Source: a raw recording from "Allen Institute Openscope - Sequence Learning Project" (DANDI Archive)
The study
Head-fixed mice on a running wheel passively watch three 2 s natural movie clips (A, B, C) while two-photon microscopy images four visual cortical areas at two depths each. Random-order sessions come before and after training on the fixed sequence A-B-C. It asks whether cortical neurons come to predict a learned sequence, and whether this is common to several areas.

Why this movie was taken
It is one of many recordings, not chosen for its content; random order, no earlier training on record, 50 min into the session. Awake male mouse 683238, 99 days, Cux2-CreERT2;Camk2a-tTA;Ai93 (GCaMP6f in upper-layer excitatory neurons, brighter when a cell fires). Anteromedial visual cortex (AM), 279 µm deep. Left: fluorescence. Right: dF/F against each pixel's clip median, 0 to +108%; a cell bright throughout looks dark there. Speckle is noise. 142 frames, about 0.42 s apart (4 raw frames averaged), 0-59.32 s; 1.21 µm pixels; spatially smoothed. Onsets (s): A 12.8, 22.8, 42.9, 46.9, 58.9; B -1.2, 2.8, 6.8, 10.8, 52.9; C 8.8, 16.8, 24.8, 30.8, 38.9, 44.9, 50.9, 56.9; grey screen in all other 2 s slots. Mean running speed 0 throughout.

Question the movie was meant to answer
Which cells, if any, change brightness, when, and is there any consistent relation to clips or grey screen?

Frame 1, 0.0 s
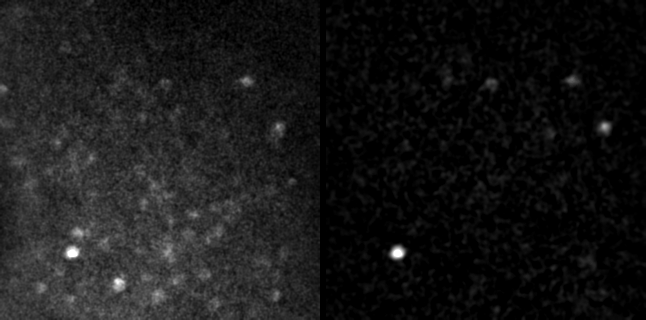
These are excitatory neurons of anteromedial visual cortex, a higher visual area, in an awake, stationary mouse. At 279 µm they probably lie in deep layer 2/3 or near its border with layer 4. They receive input from primary visual cortex, thalamus and other cortical areas, and local inhibition normally keeps firing sparse. Spikes let calcium in through voltage-gated channels. GCaMP6f binds it and brightens within tens to hundreds of milliseconds, then fades over roughly a second or less after a short burst, so each signal is a smeared record of recent spiking. With the clips in random order and no prior training, the recording probes visual responses and spontaneous activity before any sequence could be learned.

Clip B has been on for 1.2 s, and only a few cells are active. One soma is far above its own median, at the top of the dF/F scale, so it has probably just fired a burst. A distant pair is moderately raised, with one or two fainter neighbours. Another soma, close to the strongest cell, is bright in fluorescence but dark in dF/F: it sits near its usual level, through steady activity or high resting indicator signal. Most other somata are dim and near baseline. One frame cannot separate a response to B from spontaneous firing or activity carried over from before the clip.

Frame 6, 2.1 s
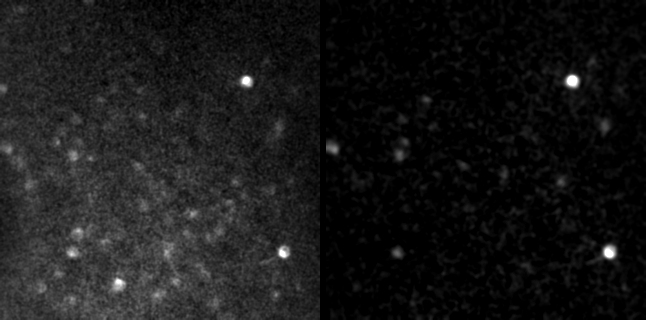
The active set turns over within about two seconds, as different neurons fire in succession. Clip B gives way to grey screen at 0.8 s. The cell that was strongest at 0 s has fallen to roughly half its starting signal by then and is weak by 1.3 s, the expected GCaMP6f decay after a burst, though a residue persists to 2.1 s. The two raised distant cells separate: one peaks at 0.4 s and fades, while the other climbs from 1.3 s to the top of the dF/F scale, suggesting sustained or repeated spiking. Another soma brightens abruptly around clip offset, then decays by 2.1 s.

During grey, a previously quiet neuron rises at 1.7 s and strengthens by 2.1 s. A thin process beside it brightens too, probably a dendrite sharing the calcium rise, perhaps through back-propagating spikes. These late rises could be offset responses, delayed effects of B, or spontaneous firing; their staggered onsets argue against one synchronous offset volley. Repeats of B must decide.

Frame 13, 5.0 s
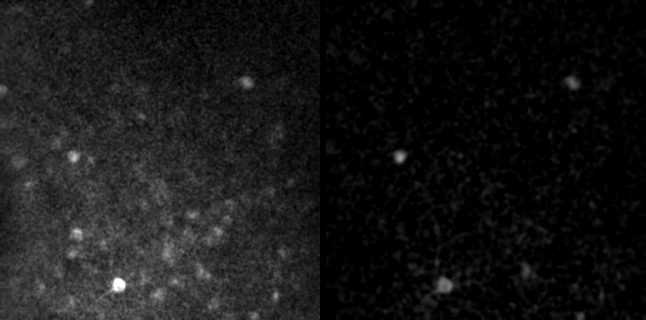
Clip B returns at 2.8 s without the same strong bursts, so spontaneous or variable firing probably explains much of the first episode, though some cells take part again. The cell that was strongest 1.2 s into the first B keeps only a weak residue at the matching phase of this one, with no new burst. One of the two cells bright during grey holds near the top of the scale past B onset, then fades by 4.2 s. The cell with the thin process declines, rebounds at 3.4 s and is gone by 5.0 s, suggesting a second, brief bout of spikes.

At 3.4 s, about 0.6 s into B, three other somata rise modestly. One of them is the soma that brightened abruptly around the first B's offset; it dips, then rises again from late in B to 5.0 s. A distant one was already faintly raised 1.2 s into the first B. These two are therefore repeat B candidates; the third strengthens at 3.8 s, then fades, and is seen once. Just after offset, the steadily bright soma rises above its own median, and a thin process beside it shows too. Its high resting signal had not prevented it reporting extra spiking.

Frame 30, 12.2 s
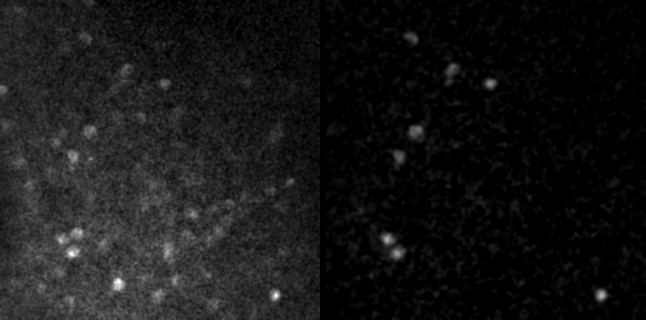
A partly recurring group of neurons now appears with clip B, though with variable strength. At 12.2 s, 1.4 s into B, eight somata are clearly raised, the broadest activity so far. One distant soma among them has now risen in all four Bs, weakly at 0.6-1.2 s in the first three and more strongly here, while staying quiet in C and grey. Another has fired around all four: near offset of the first, at 0.6 s and again around offset in the second, late in the third and 0.6 s into this one. It also stayed bright well into C after the third B, so its firing is not confined to B. A third is the cell saturated at 0 s, which did not burst in the two Bs between. Three more were raised 0.8-1.6 s into the previous B. This makes purely spontaneous firing a weaker explanation; features of B could drive these cells, with gain varying with brain state.

Other firing does not fit B. The distant neuron that was bright through the first grey period saturates again from 5.5 to 6.7 s and fades over about 3 s, too slowly for one short burst, so its spiking probably tapered. Another, near the field edge, peaks only during C, 0.9 s in. A third, bright at 10.9 s, just 0.1 s into B, may have begun firing late in C.

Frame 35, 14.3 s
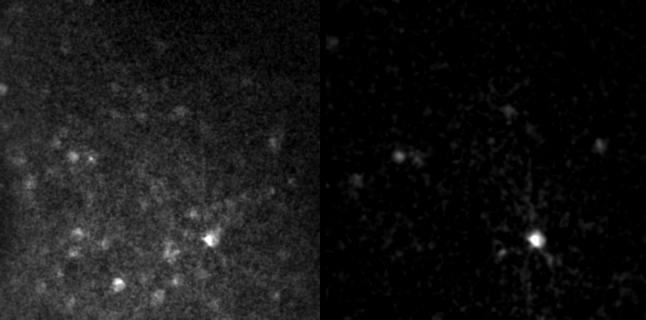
The B-associated activity subsides and firing passes to a few other neurons, most of them in brief bouts. Several of the eight somata are already weaker at 12.6 s, before B ends, and the others fade over the next second or so. That fits a short volley near 1.4 s into B better than firing sustained by the clip.

A neuron near the field edge brightens at 12.6 s, just before A starts, holds to 13.9 s, then drops, so A cannot have triggered its onset. Two of the earlier eight fire again during A: one rebounds at 13.0 s and peaks at 13.5 s, the other jumps at 13.9 s, so neither is B-exclusive.

At 14.3 s, 1.5 s into A, another soma leaps from near baseline to the top of the scale within one frame, probably a strong burst. Thin processes radiating from it brighten too, probably basal dendrites carrying back-propagating spikes. This is the first A shown, so these peaks are only candidate A responses.

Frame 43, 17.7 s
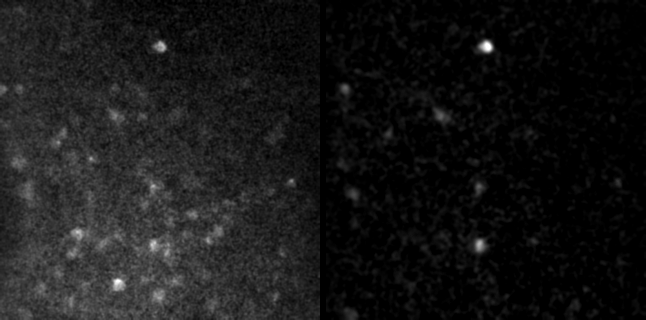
The strongly bursting neuron fires again after A ends, so its activity is not confined to the clip. Its soma dims at 14.7 s, returns to the top of the scale by 15.6 s, during grey, then falls sharply between 16.0 and 16.4 s. That rebound needs new spikes, since calcium clearance alone would only lower the signal. Its thin processes have already faded by 14.7 s and return only faintly around 15.1 s, perhaps because thin dendrites clear calcium faster than the soma and the later spikes drove them less strongly. A close neighbour rises briefly during the same grey period, but most of the population is quiet.

Clip C starts at 16.8 s. At 17.7 s one distant soma reaches the top of the scale, another is moderately raised and several are faint, a small near-synchronous group that makes candidate C responses. The strongest was already faintly raised at 16.4 s, before C, so C may have boosted its firing but did not start it. The edge neuron that peaked 0.9 s into the previous C is barely raised at the same phase here, so this C does not reproduce that response.

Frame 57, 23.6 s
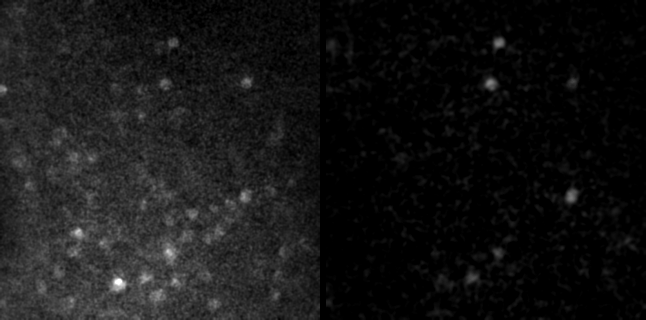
Firing passes from the C-associated group to a sequence of mostly different neurons, several active while the screen is grey. The strongest cell at 17.7 s stays high at 18.5 s, late in C, then fades through 20.6 s; another raised soma is already near baseline by 18.5 s. At that time another soma and a neighbouring pair are raised, so activity shifts between cells even within one clip.

During grey, a distant neuron is bright by 19.8 s and keeps a weaker signal to 23.6 s, longer than one brief burst should leave, so some spiking probably continued. One member of the pair fades, then climbs close to the top of the scale at 21.5 s, which needs new spikes about 2.7 s after C ended. Recurrent or spontaneous activity explains this better than a simple offset response.

Another neuron is bright at 22.7 s, just before A, so A did not trigger it, and it dims as A starts. By 23.6 s, 0.8 s into A, three other somata are raised. One is the distant soma that rose in every B and peaked early in the first A: silent just before this A, it is up within 0.3 s of onset. Its repeat makes it a real candidate for a response to both A and B. The other two are candidates seen for the first time, one of them a neighbour of the earlier C-active cell.

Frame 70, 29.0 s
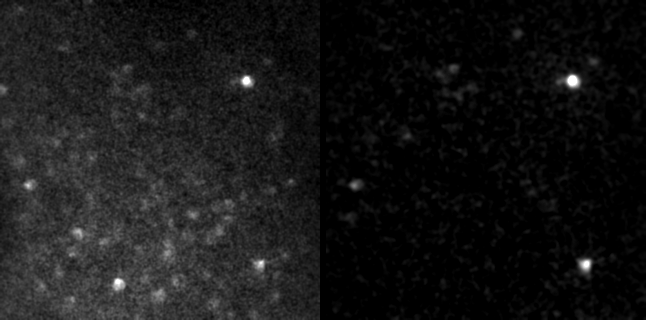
One neuron fires strongly in the middle of A, then the population falls almost silent before a few cells become active on grey screen. Of the three candidate A cells, two dim to near baseline by 24.4 s, while the third first surges close to the top of the scale at 24.0 s, about 1.2 s into A, with a faint process beside it that is probably a dendrite. It then drops steeply and is gone by 25.2 s, as after a short burst.

C weakly engages the network this time. Almost nothing is raised 0.4 s in, and at 1.3 s there is only one moderate soma plus the steadily bright cell, modestly above its median. The strong, near-synchronous activity of the previous C is not evident, which weakens it as a reliable C response.

The edge neuron that peaked during C at 9.7 s is silent through nearly all of this clip, begins to rise about 0.1 s after offset and is at the top of the scale at 27.3 s, then mostly decays within 0.9 s, as after a short burst. It could be a late, offset or spontaneous event. Another neuron, moderately active from 27.3 to 28.6 s, surges at 29.0 s as a distant soma, already rising at 28.6 s, becomes strong. At 2.2 s after offset, recurrent or state-driven firing is probably the better explanation.

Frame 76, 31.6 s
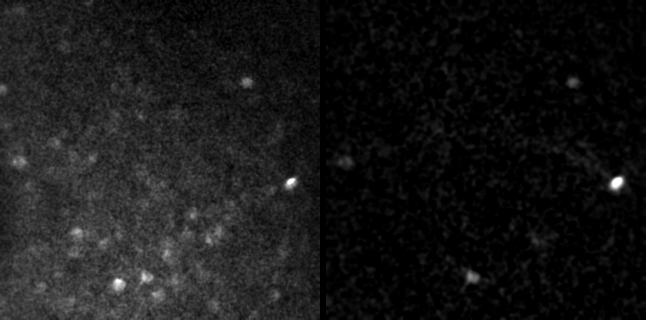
The network drains from grey-period firing towards silence, then a few different neurons fire early in C (onset 30.8 s), the second C running with no other clip between. The cell that surged at 29.0 s stays at the top of the scale to 29.8 s, then declines steadily and is still faintly raised at 31.6 s. That tail outlasts a brief burst, so its spiking probably tapered as indicator and calcium cleared. Its distant partner fades to near baseline by 31.1 s. Neither shows renewed firing with C, consistent with activity generated within the circuit rather than by the screen.

One soma rises weakly at 30.7 s, before C, and is gone by 31.1 s. Then at 31.6 s, 0.8 s into C, the edge neuron leaps from baseline to the top within one frame, probably a strong burst. A faint process trailing from it is probably a dendrite carrying back-propagating spikes. This is the cell that peaked 0.9 s into C at 9.7 s, so it now has two strong C responses at nearly the same phase, against one weak trial and one that came only after offset. A second soma, beside the steadily bright cell, rises moderately and a third faintly; these could be chance firing.

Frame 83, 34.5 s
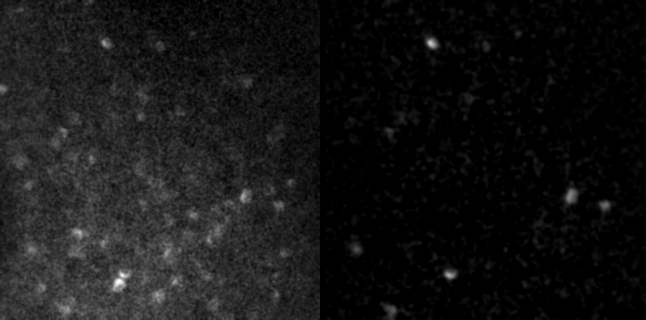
Firing passes from the candidate C cells to a different set of neurons once the screen turns grey at 32.8 s. The edge neuron stays near the top of the scale to 32.4 s, is only slightly lower at 32.8 s and nearly gone by 33.7 s, so it probably kept spiking through the second half of C. Its weaker partner surges to the top at 32.0 s, then fades within about a second, as after one short burst. A third soma begins rising at 32.4 s, while C is still on, and peaks at 32.8 s, so this is not a pure offset response.

By 33.7 s a soma touching the steadily bright cell is strongly active and another is moderately raised. Two more climb from 34.1 to 34.5 s as the first fades. These staggered onsets, 0.9 s or less to 1.7 s into grey, fit recurrent or spontaneous firing better than one offset volley, though delayed effects of C remain possible.

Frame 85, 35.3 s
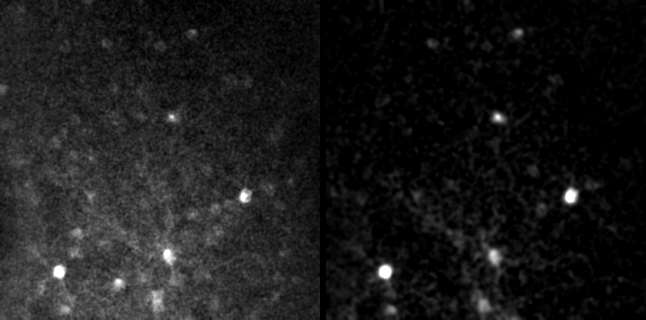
With the screen still grey, the network moves from a few scattered active cells to its broadest activity since this grey period began. One of the two neurons that were climbing at 34.5 s keeps rising to the top of the scale by 34.9 s and holds there, so it probably keeps spiking. The other fades, and the soma touching the steadily bright cell is near baseline by 34.9 s.

A previously quiet soma is moderately raised at 34.9 s and saturates the scale by 35.3 s, while another, faint at 34.9 s, strengthens with thin processes around it. These are probably dendrites sharing its calcium rise. A third soma jumps up at 35.3 s, two others rise moderately, and the neuropil between cells brightens faintly, suggesting wider input, although slight axial tissue movement could contribute because several resting somata dim together.

At 2.1-2.5 s after C, with no stimulus change, shared recurrent or state-driven input explains this better than an offset response.

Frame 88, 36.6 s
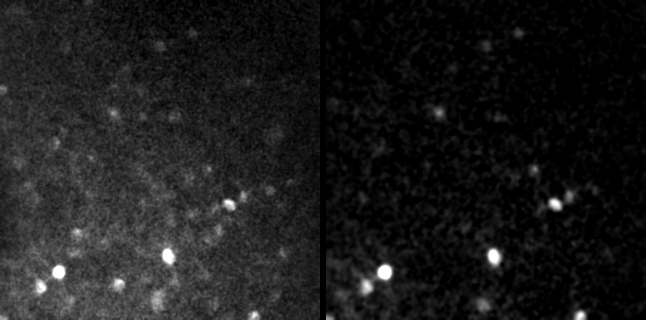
The grey-period burst keeps going but changes membership, with firing passing between cells that are often close neighbours. Of the two somata saturated at 35.3 s, one holds at the top of the scale to 36.6 s, probably through continued spiking. The other stays bright to 35.8 s, then drops sharply by 36.2 s. As it falls, an adjacent soma, faint at 35.8 s, climbs to near the top, while the next one along stays faint and fades.

The soma with thin processes saturates by 35.8 s and stays high, but its processes largely fade by 36.2 s, again as if dendrites clear calcium faster than the soma. A neighbour of the persistent cell and a soma at the field edge both strengthen from 36.2 s, while the neuron that jumped at 35.3 s decays.

All this occurs 3.0-3.8 s after C, so recurrent or state-driven activity is likelier than an offset response. Adjacent cells may share input; direct coupling cannot be inferred.

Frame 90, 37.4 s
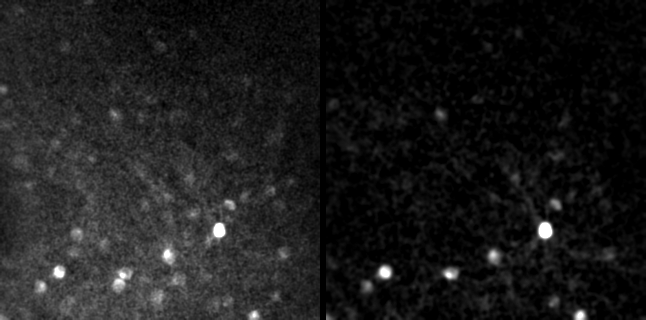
The grey-period burst goes on by replacing its members: earlier cells wind down while one neuron fires very strongly. Quiet at 36.6 s, that neuron is moderately raised at 37.0 s and saturates the scale by 37.4 s. Such steep growth probably reflects a burst that accelerated or summed over several hundred milliseconds. A thin process leading away from its soma brightens only at 37.4 s, probably a basal or oblique dendrite filled by back-propagating spikes.

Two nearby somata, both near or at the top of the scale at 36.6 s, fade steadily to moderate levels, as expected when spiking slows or stops. The soma touching the steadily bright cell jumps from baseline at 37.4 s; it appears to be the one active at 33.7 s, so this is a second bout within the same grey period. The edge soma stays strong, while the long-active cell is only slightly lower.

The next C is still 1.5 s away and the last ended over 4 s ago, so internally generated activity remains the best explanation.

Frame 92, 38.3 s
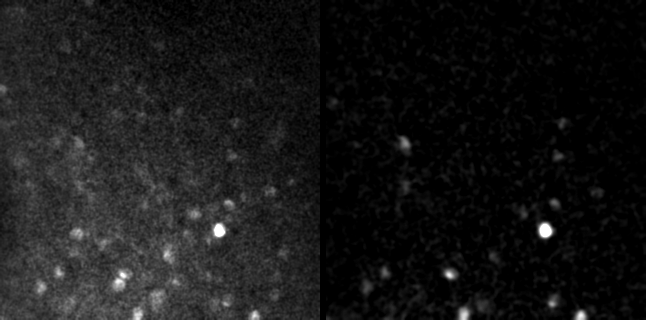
The grey-period burst is winding down in most of its earlier members, while a few new neurons join. The very strongly firing cell stays saturated through 38.3 s, either because it keeps spiking or because its calcium load was large; the clipped scale hides any early decay. Its thin process has already faded by 37.9 s, again before the soma.

One soma still bright at 37.4 s drops steeply to a faint residue by 38.3 s, and another nearby fades almost to baseline, so their spiking has probably slowed or stopped. The soma touching the steadily bright cell peaks at 37.9 s and then weakens slightly. The faint diffuse neuropil signal also falls, consistent with shared input receding.

Meanwhile, a quiet soma at the field edge appears at 37.9 s and strengthens, a distant one rises moderately and holds, and a third climbs more slowly. All three precede the next C (38.9 s), so it cannot have triggered them; with random clip order, continued internal activity is likelier than learned anticipation.

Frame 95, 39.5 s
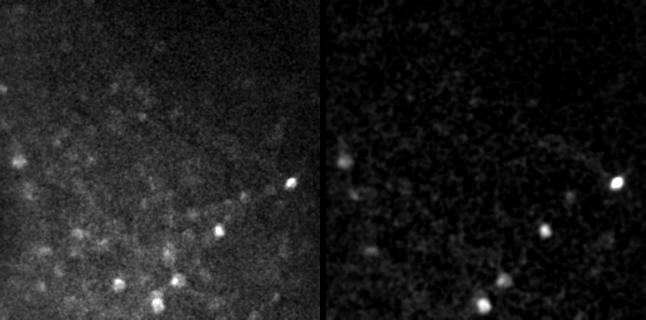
The grey-period burst is nearly over, and a few different neurons fire just after clip C starts at 38.9 s. The soma touching the steadily bright cell, the edge cells and the distant soma lose most of their signal by 39.1 s, mostly within about a second, as expected once spiking stops. The very strongly firing neuron comes off the top of the scale only by 39.5 s, so a large calcium load is finally clearing.

One soma brightens from 38.7 s, just before C, and strengthens through 39.5 s, so C did not start it but might have added to it. At 39.5 s, 0.6 s into C, the edge neuron leaps from baseline to the top of the scale, with a faint process, probably a dendrite, trailing from it, while two other somata rise moderately. This is the same cell, in the same place, that burst 0.8-0.9 s into the Cs at 8.8 and 30.8 s. Three strong early-C onsets in one neuron make a visual response to C likely, though two other Cs failed to drive it in time. The neuropil also brightens from 39.1 s and at 39.5 s is brighter than at any earlier time, by about 4% over its usual level, perhaps axons and dendrites sharing input evoked by C.

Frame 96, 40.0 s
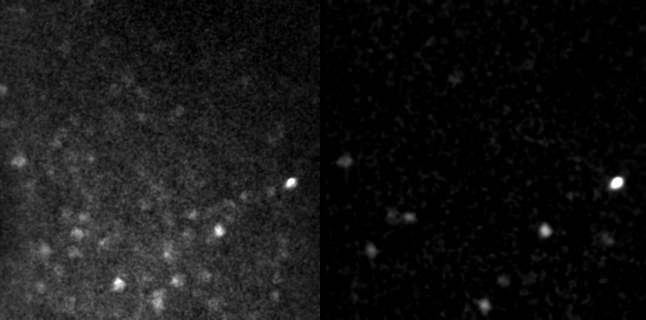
C now engages one neuron strongly and the rest of the network only weakly. At 40.0 s, 1.1 s into the clip, the neuron near the field edge is still at the top of the dF/F scale. Either it keeps spiking or its first burst left a large calcium load, which the clipped scale would hide. The faint process trailing from it has all but vanished, so thin dendrites again seem to clear calcium ahead of the soma.

Most other cells that were active at 39.5 s are losing signal. Two neighbouring somata drop sharply within one frame, as expected when spiking stops and calcium clears, while two others dim only slightly, perhaps because sparse spiking continues.

Two adjacent somata, near baseline at 39.5 s, rise weakly together, and another nearby stays modestly raised. The pair may share input late in C, but their rise is small and seen here only once, so chance firing remains plausible.

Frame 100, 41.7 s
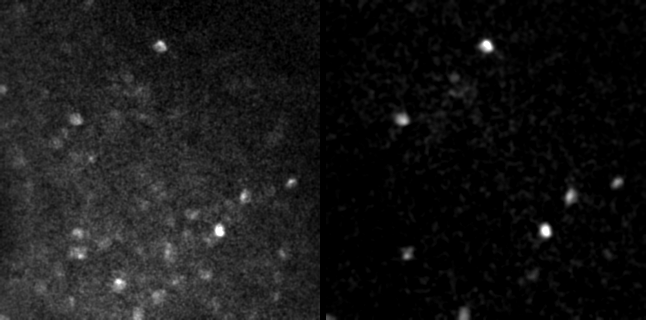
Firing passes from the edge neuron to a second cell late in C, then to a small, nearly synchronous group once the screen is grey. The edge neuron dims steadily from 40.4 s to a moderate signal at 41.7 s, as expected if its spiking tapered and a large calcium load is clearing.

The neuron that fired very strongly during the long grey-period burst, still fading at 40.0 s, surges back to the top of the scale at 40.4 s, 1.5 s into C. Decay alone could not raise it, so this is a second burst from the same cell, once in grey and once in C, which argues against a C-specific response. It dims only slightly by 41.7 s, so spiking probably continued past clip offset at 40.9 s. A neuron between these two starts rising at 40.8 s, just before offset, and keeps strengthening, so offset did not trigger it. The weakly raised pair has almost gone by 40.8 s.

At 41.7 s, 0.8 s into grey, two distant somata leap from baseline and two others rise moderately. Their near-common onset suggests shared input: a delayed offset response is possible, but recurrent or state-driven firing fits equally well. The brightest of them is the distant cell that was strongest in C at 17.7 s, so its firing is not confined to that clip.

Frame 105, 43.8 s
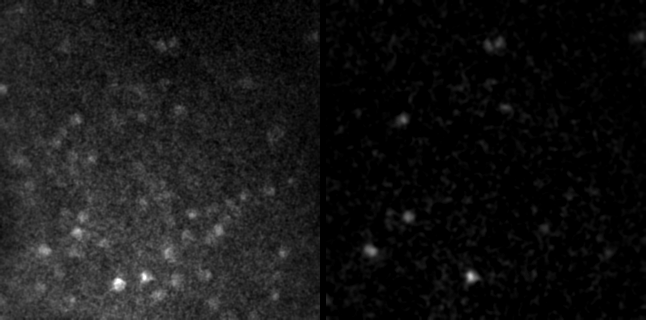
The small grey-period group comes apart and drains, and different cells take over early in clip A. Of the two somata that leapt together at 41.7 s, one stays near the top of the scale to 42.1 s and then fades, while the other saturates from 42.1 to 42.9 s and is faint by 43.8 s. A shared input may have started both, but only the second probably kept spiking. The cell that surged late in C falls steadily after 42.1 s, as expected once its spiking stops.

A diffuse, irregular patch brightens at 42.1 s and persists to 42.9 s, probably dendrites or an out-of-focus neuron; it precedes A.

The distant soma that rose in the first two As and in every B rises again at 43.3 s, 0.4 s into A, from baseline at onset, and is nearly gone by 43.8 s. A brief, early response in all three As so far, with silence in C and grey, makes it the most dependable clip-related cell yet. By 43.8 s a soma near the steadily bright cell jumps from baseline, and two others strengthen, both of which were weakly raised in C at 40.0 s. A fourth, beside the residue of the first fading cell, also rose in the previous A. Apart from that repeat, spontaneous firing remains plausible for these later cells.

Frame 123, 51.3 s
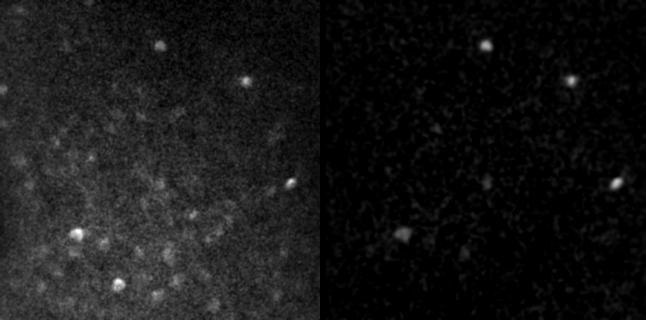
The network passes activity between small groups, falls almost silent, then re-engages around clip C. One soma beside the steadily bright cell fires strongly late in A, at 44.6 s, and is still raised as C starts. Most of the moderate group from 43.8 s does not rise in the next A, apart from one soma weakly at 48.0 s, which weakens those cells as A responses. The distant soma that has risen in every A and B does so again, within 0.2 s of this A's onset, though less strongly.

The edge neuron jumps 1.0 s into C (45.9 s), is near baseline by 47.5 s, and is bright again at 51.3 s, 0.4 s into the next C, after silence just before it. It has now begun firing 0.4-1.0 s into five of seven Cs, failing in the one at 16.8 s and firing only after offset of the one at 24.8 s. That is a consistent but not obligatory relation to C.

The field is almost silent at 48.8 s and 50.1 s, but between them, in grey, the soma that was saturated at 0 s and one near the field edge fire moderately. Besides the edge neuron, three somata are raised at 51.3 s; all three were already active at 50.9 s, before C, so C did not start them.

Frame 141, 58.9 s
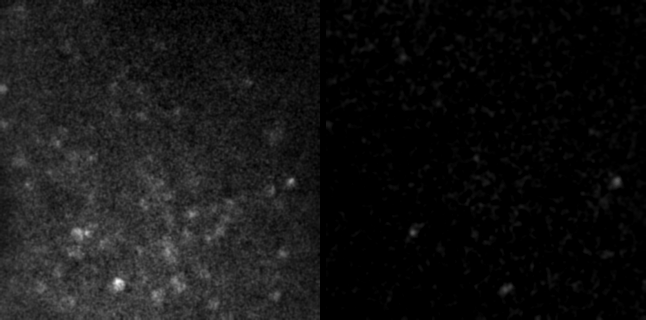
The network keeps passing activity among a few neurons, and the edge neuron now starts before a C as well as firing in one. It peaks at 51.7 s, 0.8 s into C, stays raised late in the clip and is faint 1.0 s into B. At 56.4 s, 0.5 s before the next C, it reaches the top of the scale, so C did not start that bout. It dips at 56.8 s, climbs again within 0.3 s of C onset and peaks at 57.6 s. That second rise needs new spikes, so C may have added to ongoing firing.

Another soma fires strongly at 52.6 s, late in C, with faint processes that are probably dendrites. B gets only modest activity at 53.9 s, but the distant soma that has risen in every A and B is part of it, weakly raised from 0.5 to 1.0 s. A soma at the field edge then bursts 1.7 s into B and is still strong just after offset at 55.1 s. The rest of the earlier B group stays quiet throughout this clip, so its response was not stable.

At 58.9 s, as A begins, only weak signals remain. Sparse recurrent or state-driven firing explains most events, but two cells stand apart: the edge neuron, usually active in C, and the distant soma, active early in A and B.

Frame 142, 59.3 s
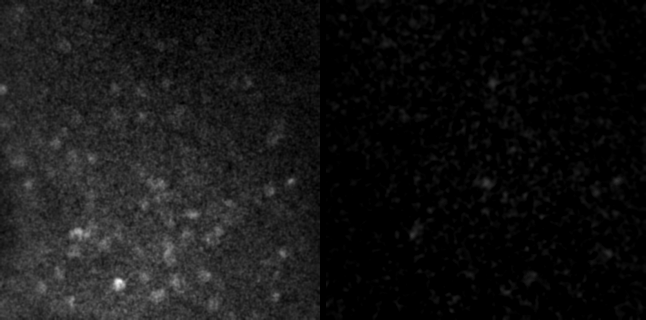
The network stays nearly silent 0.4 s into clip A, with no strong early recruitment by the clip's onset. The three somata still weakly raised at 58.9 s all lose signal by 59.3 s. This fits calcium clearing from GCaMP6f after earlier spiking, with no sign of renewed firing. A few other somata become faintly visible. One is the distant soma that rose early in all four previous As: it is just above its noise here, weaker than the moderate signals it showed 0.2-0.4 s into those clips, so a small or later response is possible but not established. The steadily bright cell stays near its own median.

Other candidate A activity appeared about 0.8-1.5 s into the clip, and the recording ends before that phase, so this trial cannot test it. It does show that A's onset does not reliably trigger a rapid volley across the population. That could reflect weak drive, selectivity for later parts of the movie, or strong inhibition, which these data cannot separate.

